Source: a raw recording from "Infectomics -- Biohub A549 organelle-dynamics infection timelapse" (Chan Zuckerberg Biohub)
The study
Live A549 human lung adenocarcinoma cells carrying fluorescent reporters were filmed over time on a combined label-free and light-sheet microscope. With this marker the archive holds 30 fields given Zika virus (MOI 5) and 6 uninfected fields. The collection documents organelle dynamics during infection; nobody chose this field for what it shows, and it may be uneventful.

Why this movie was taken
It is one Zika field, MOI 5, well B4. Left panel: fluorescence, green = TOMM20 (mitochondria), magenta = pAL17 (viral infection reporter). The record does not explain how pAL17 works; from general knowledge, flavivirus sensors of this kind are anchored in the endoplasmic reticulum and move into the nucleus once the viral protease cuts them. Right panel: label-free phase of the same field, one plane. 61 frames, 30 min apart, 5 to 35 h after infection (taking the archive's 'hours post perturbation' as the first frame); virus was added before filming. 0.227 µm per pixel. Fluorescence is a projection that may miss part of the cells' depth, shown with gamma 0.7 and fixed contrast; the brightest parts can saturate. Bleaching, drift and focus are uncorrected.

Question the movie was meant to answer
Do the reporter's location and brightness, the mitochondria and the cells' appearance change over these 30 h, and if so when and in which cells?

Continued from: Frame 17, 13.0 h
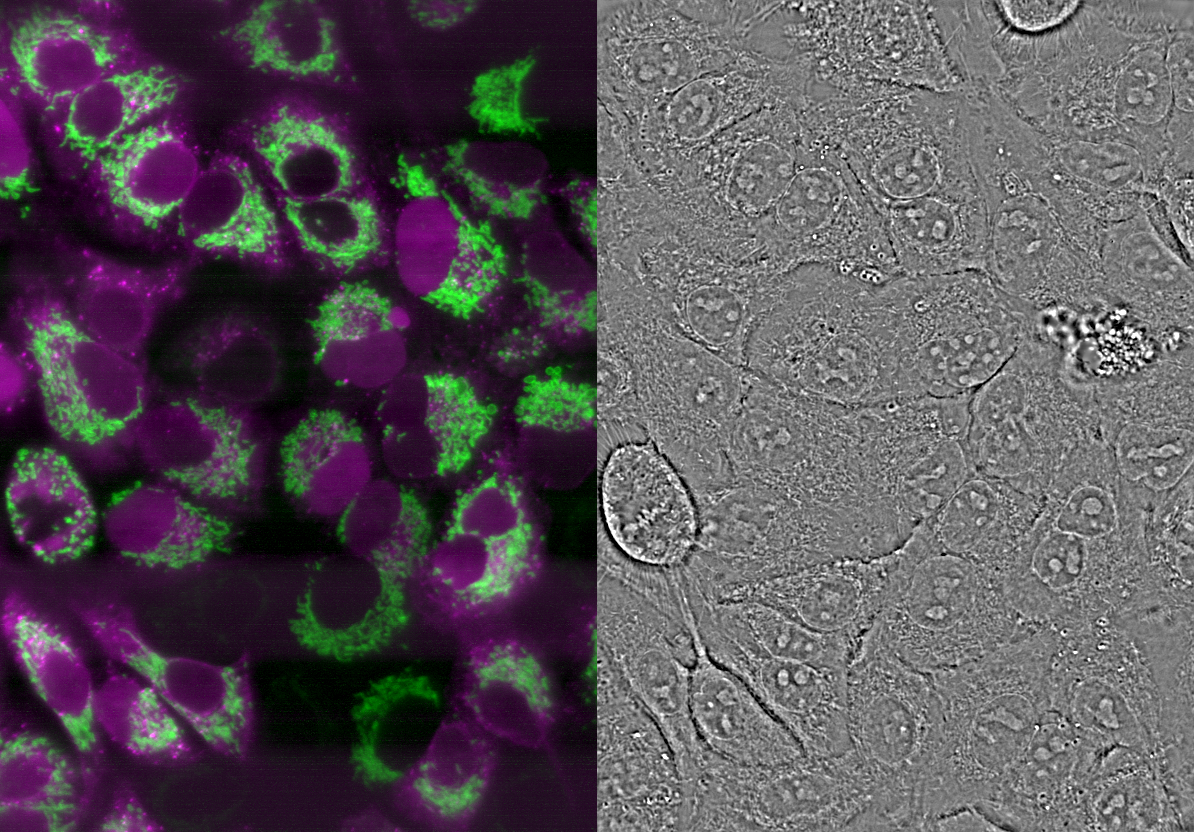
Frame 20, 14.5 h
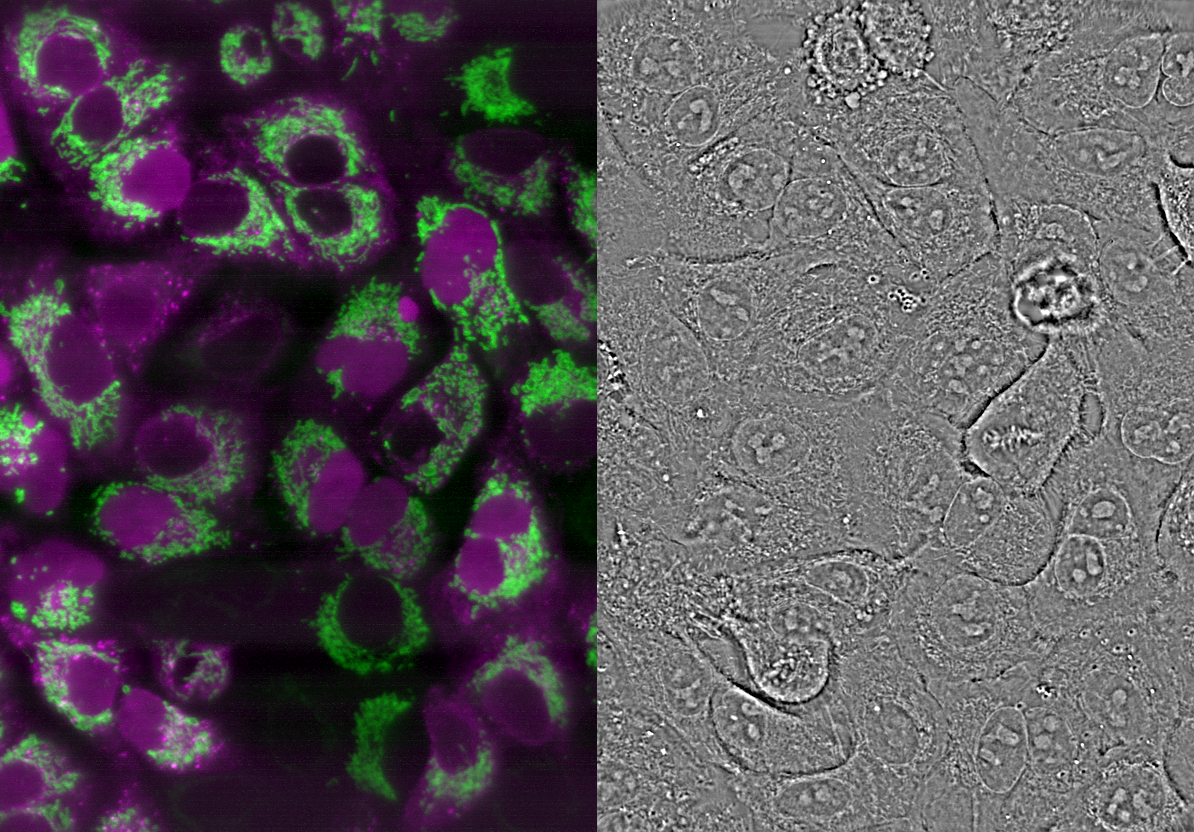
Division dominates this interval. The left-edge cell, rounded at 13.0 h, has split by 13.5 h, confirming mitosis, and by 14.5 h both daughters have spread and re-formed nuclei filled with pAL17. A granular cell at the top rounds up by 13.5 h and forms two daughters by 14.0 h, which carry refractile beads by 14.5 h. Their mother already had beads along its edge at 13.0 h, so these are probably inherited granules more than division blebs or apoptosis.

Right of center, a cell with a nuclear area at 14.0 h has disassembled it by 14.5 h. Phase shows a metaphase plate, while the previously clustered mitochondria are scattered around a dark center. This directly supports reading such centers as chromosomes excluding pAL17. A spindle-shaped cell at lower left contracts with a similar center, so it is probably also entering mitosis.

Both candidate responders, and the cell left of the upper pair, keep bright nuclei; the upper pair stay dark. In a binucleate cell right of center, both nuclei, darker than their cytoplasm at 13.0 h, have nearly matched it by 14.5 h. Since new daughters also have prominent nuclear pAL17, nuclear brightness alone cannot establish protease activity.

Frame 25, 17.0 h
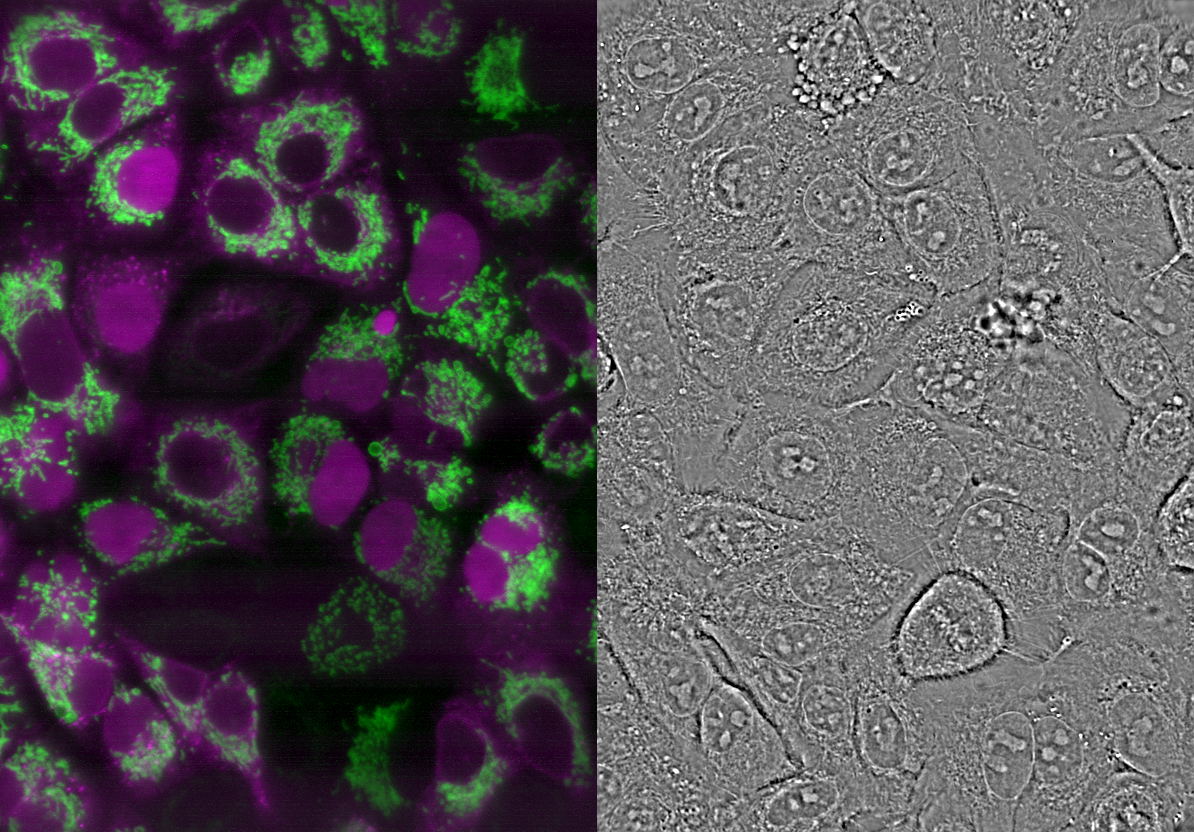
Sensor switching becomes convincing in some cells while others keep dividing. Right of center, a binucleate cell brightens in both nuclei together: darker than the surrounding cytoplasm at 13.0 h, they clearly outshine it by 15.5 to 17.0 h. It does not divide, so post-mitotic re-import cannot explain this; release from the ER by protease is the likeliest cause. The nucleus left of the upper pair keeps growing brighter without dividing too, and a cell below it, toward the left edge, follows as its cytoplasmic puncta thin. The upper pair stay dark.

The metaphase cell right of center splits by 15.0 h, and its daughters rebuild dim pAL17-filled nuclei. The spindle-shaped lower-left cell also divides by 15.0 h. A TOMM20-bright cell at the right edge forms a plate at 16.0 h and two daughters by 16.5 h. Below center, the cell with almost no pAL17 keeps a mitochondrial collar until 16.5 h, then rounds around a metaphase plate at 17.0 h with its network broken into scattered short pieces, consistent with mitotic fission.

Mitochondrial rings in a new daughter last from 15.5 to 17.0 h, so they can be longer-lived than I suggested. The dead cell breaks into smaller bodies.

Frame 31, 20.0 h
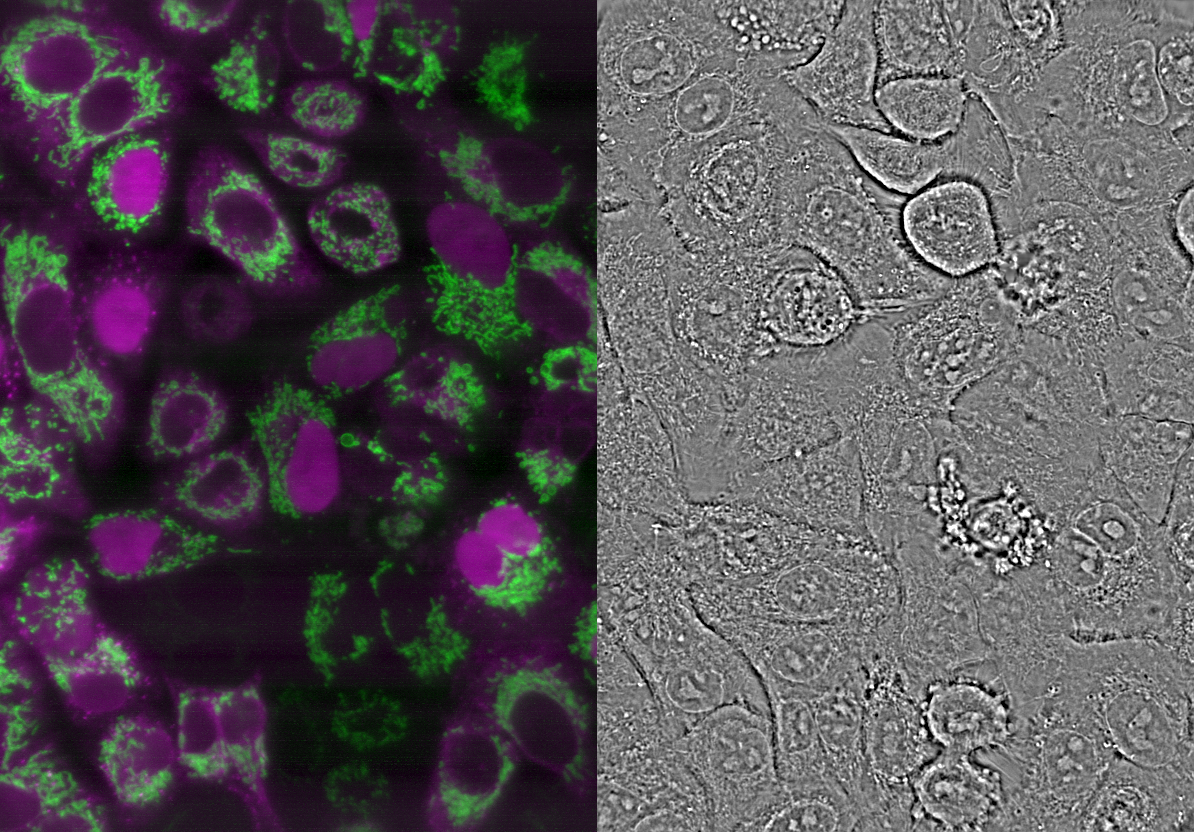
More cells complete the expected sensor switch, while dark-nucleus cells divide and one cell dies. The binucleate cell right of center, the nucleus left of the upper cluster and the one toward the left edge keep brightening without dividing, roughly doubling since 14 h although bleaching works against them. A fourth, at lower left, brightens more modestly as its cytoplasm darkens. This gain in the nucleus with loss outside fits release from the ER and import.

In the dark-nucleus upper cluster, one cell rounds at 19.5 h and is two daughters by 20.0 h, as its neighbour forms a metaphase plate. The cell left of center and the almost pAL17-free one near the bottom also divide by 20.0 h. A dark nucleus cannot prove they are uninfected, since the protease may not have built up yet.

Below and right of center, a cell with moderate nuclear pAL17 and ordinary-looking mitochondria at 19.0 h collapses into refractile blebs by 19.5 h and loses that signal, suiting apoptosis.

The weakly labelled cell left of center rounds by 17.5 h and stays contracted without dividing, so stress or mitotic arrest is possible. The central micronucleus fades mostly between 17.5 and 18.5 h while its main nucleus keeps pAL17, probably because its fragile envelope ruptured.

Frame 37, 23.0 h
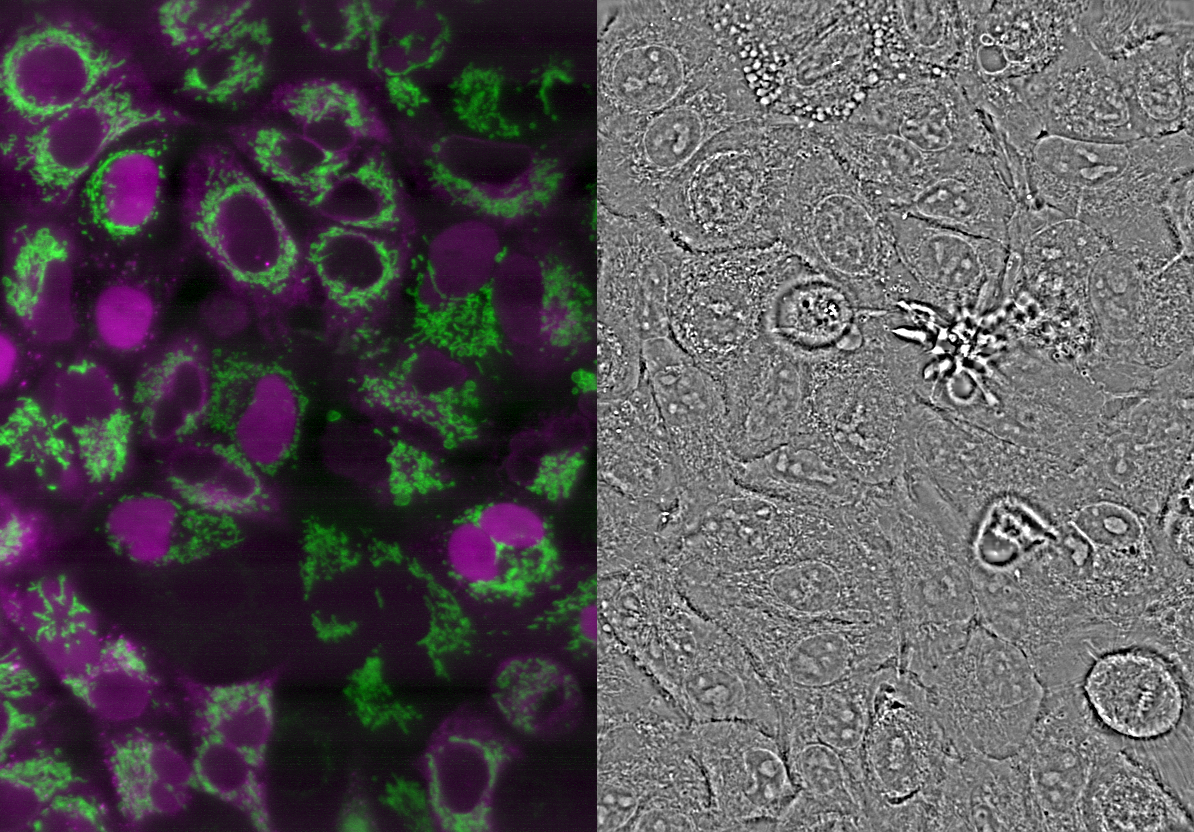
The cell layer keeps dividing while another cell dies. The upper-cluster metaphase cell splits by 20.5 h, and by 21.0 h its daughters rebuild dark nuclei, soon wrapped by tubular mitochondria. The elongated left-edge cell scatters its mitochondria at 20.5 h and is two daughters by 21.0 h. At lower right, a cell with a large dark nucleus rounds up around a metaphase plate by 23.0 h, its mitochondria dispersed.

The granular central cell, the one whose micronucleus had faded, collapses between 21.0 and 21.5 h into a blebbed mass. It loses its moderate nuclear pAL17 and leaves faint mitochondrial fragments, then becomes spiky, suggesting apoptosis. An already abnormal nucleus may have contributed, so viral killing is only one possible cause.

The two bright nuclei at upper left and the binucleate cell right of center keep their signal without dividing, fitting sustained protease release. However, the earlier responder just right of the upper cluster dims more than these do, weakening its case; flattening, bleaching or reporter turnover could explain this. The contracted cell left of center still has not divided after five hours, making ordinary mitosis unlikely.

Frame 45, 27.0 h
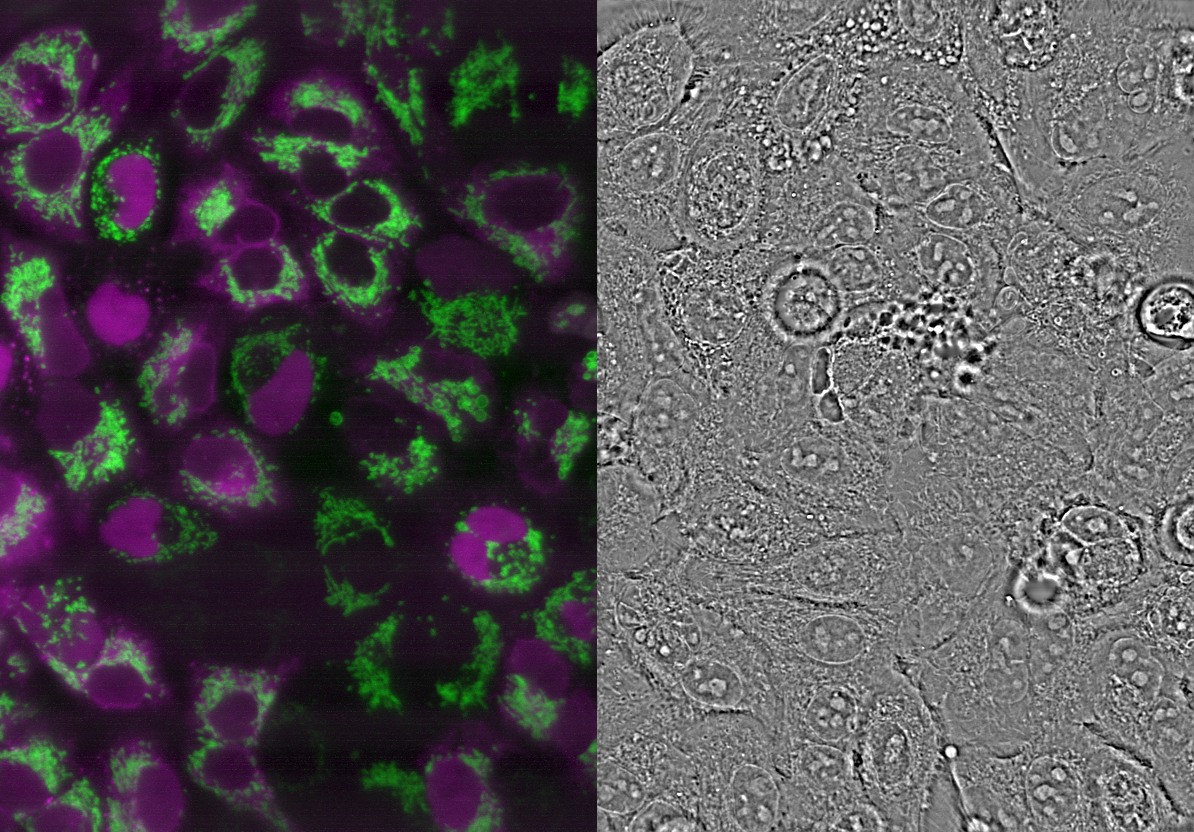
Some likely infected cells now share a second feature: cytoplasm fills a hollow on one side of their pAL17-bright nuclei. The cell left of the upper cluster has an indented nucleus from 24.5 h, with its mitochondria short and punctate around it, and the nucleus of the candidate below the center becomes a crescent. Right of center the look is similar but the cause differs: that cell has two nuclei, pressed together in a V around rounded, partly ring-like mitochondria. In A549 cells, Zika replication vesicles are known to gather on one side of the nucleus (PMC13288479), so a growing replication site could press into it, though no such site is visible here.

A dark-nucleus cell left of the cluster instead rounds by 23.5 h and is two daughters by 24.0 h. By 27.0 h they show pAL17 rims around dark nuclei, as expected of uncut sensor at the ER and nuclear envelope. The lower of two cells left of center is starting to fill a nucleus that was dark at 24 h. The top-left cell rounds and scatters its mitochondria at 27.0 h, probably entering mitosis.

Two more cells become blebbed masses, at the right edge by 25.0 h and the left edge by 25.5 h. The left-edge one compacts its mitochondria beforehand without a bright nucleus, so death does not require a reporter switch.

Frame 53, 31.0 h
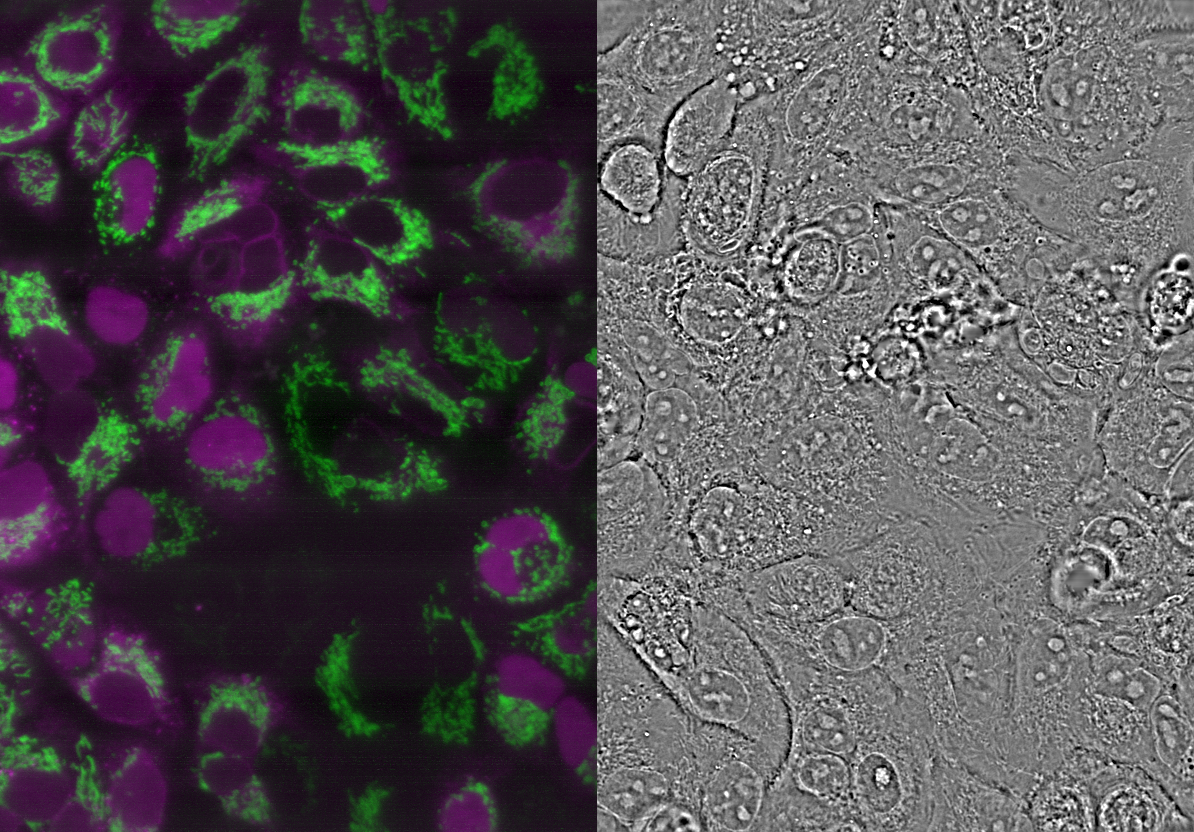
Several cells make a clear sensor switch, and one likely infected cell dies. The two cells left of center, sisters born in the 20 h division, turn on together: nuclei that were dark, with pAL17 concentrated in perinuclear cytoplasm at 24 to 26 h, brighten until about 31 h, the upper roughly threefold after 27.0 h, as the cytoplasmic signal falls. Their nuclei were unobstructed while still dark, so shifting mitochondria cannot explain this. It fits cleavage at the ER and nuclear import, perhaps of an infection inherited from their mother. At lower right, a cell that re-formed a dark nucleus after the 23 h mitosis and a neighbour also fill theirs by 29 to 30 h.

The candidate below the center, with the crescent nucleus, shrinks by 28.5 h into a blebbed mass that loses nuclear pAL17, probably by apoptosis. Other bright-nucleus cells survive. A neighbour's mitochondria spread into the vacated area, probably as that cell covers the gap.

The top-left cell has divided by 27.5 h, and the one below it, with a dim nucleus, by 31.0 h. An almost pAL17-free cell below center rounds at 30.5 h and divides by 31.0 h.

The long-contracted cell shifts against the upper cluster, where a pAL17 ring appears around its position from 30.5 h. A neighbour may be engulfing it, though overlap could look similar.

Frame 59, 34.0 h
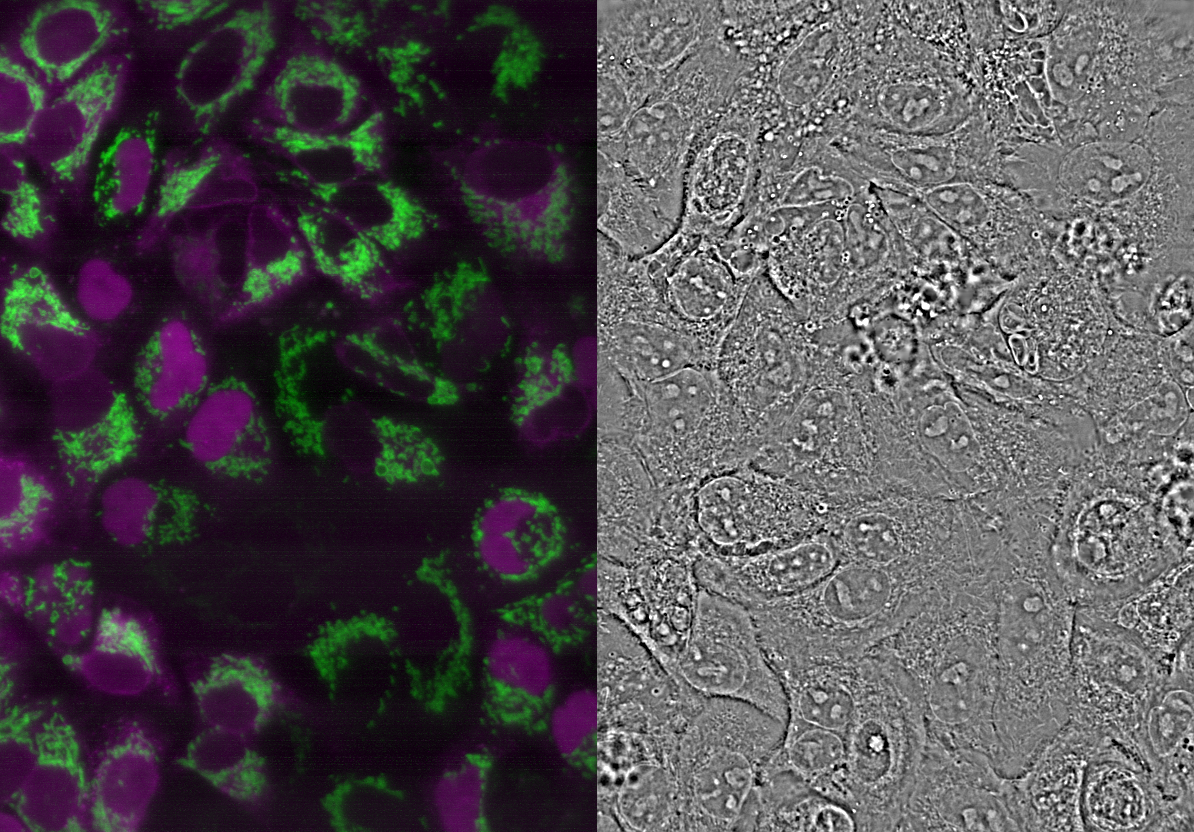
The likely infected cells sustain their response rather than multiply: the indented nucleus left of the upper cluster, the two sister cells left of center and the late responders at lower right stay bright with pAL17, and I see no convincing new switch. In the lower sister the mitochondria move off the nucleus by 32.0 h into a cap on one side, while its nuclear signal stays about level, so import has probably reached a plateau. The upper sister's nucleus is elongated and concave by 33.0 h. The right-of-center cell still holds mitochondria between its two bright nuclei without dying.

The two upper-left daughters flatten by 31.5 h and rebuild tubular networks around dim nuclei, finishing a normal return to interphase. I see no clear new division. Another cell, at lower left, is a blebbed mass by 33.0 h.

The pAL17 ring around the long-contracted cell breaks up by 32.5 h, and by 34.0 h a broader, flatter granular cell lies there with a faint, uneven reporter patch. Re-spreading of that cell now seems at least as likely as my engulfment idea, though breakdown of an engulfed cell remains possible.

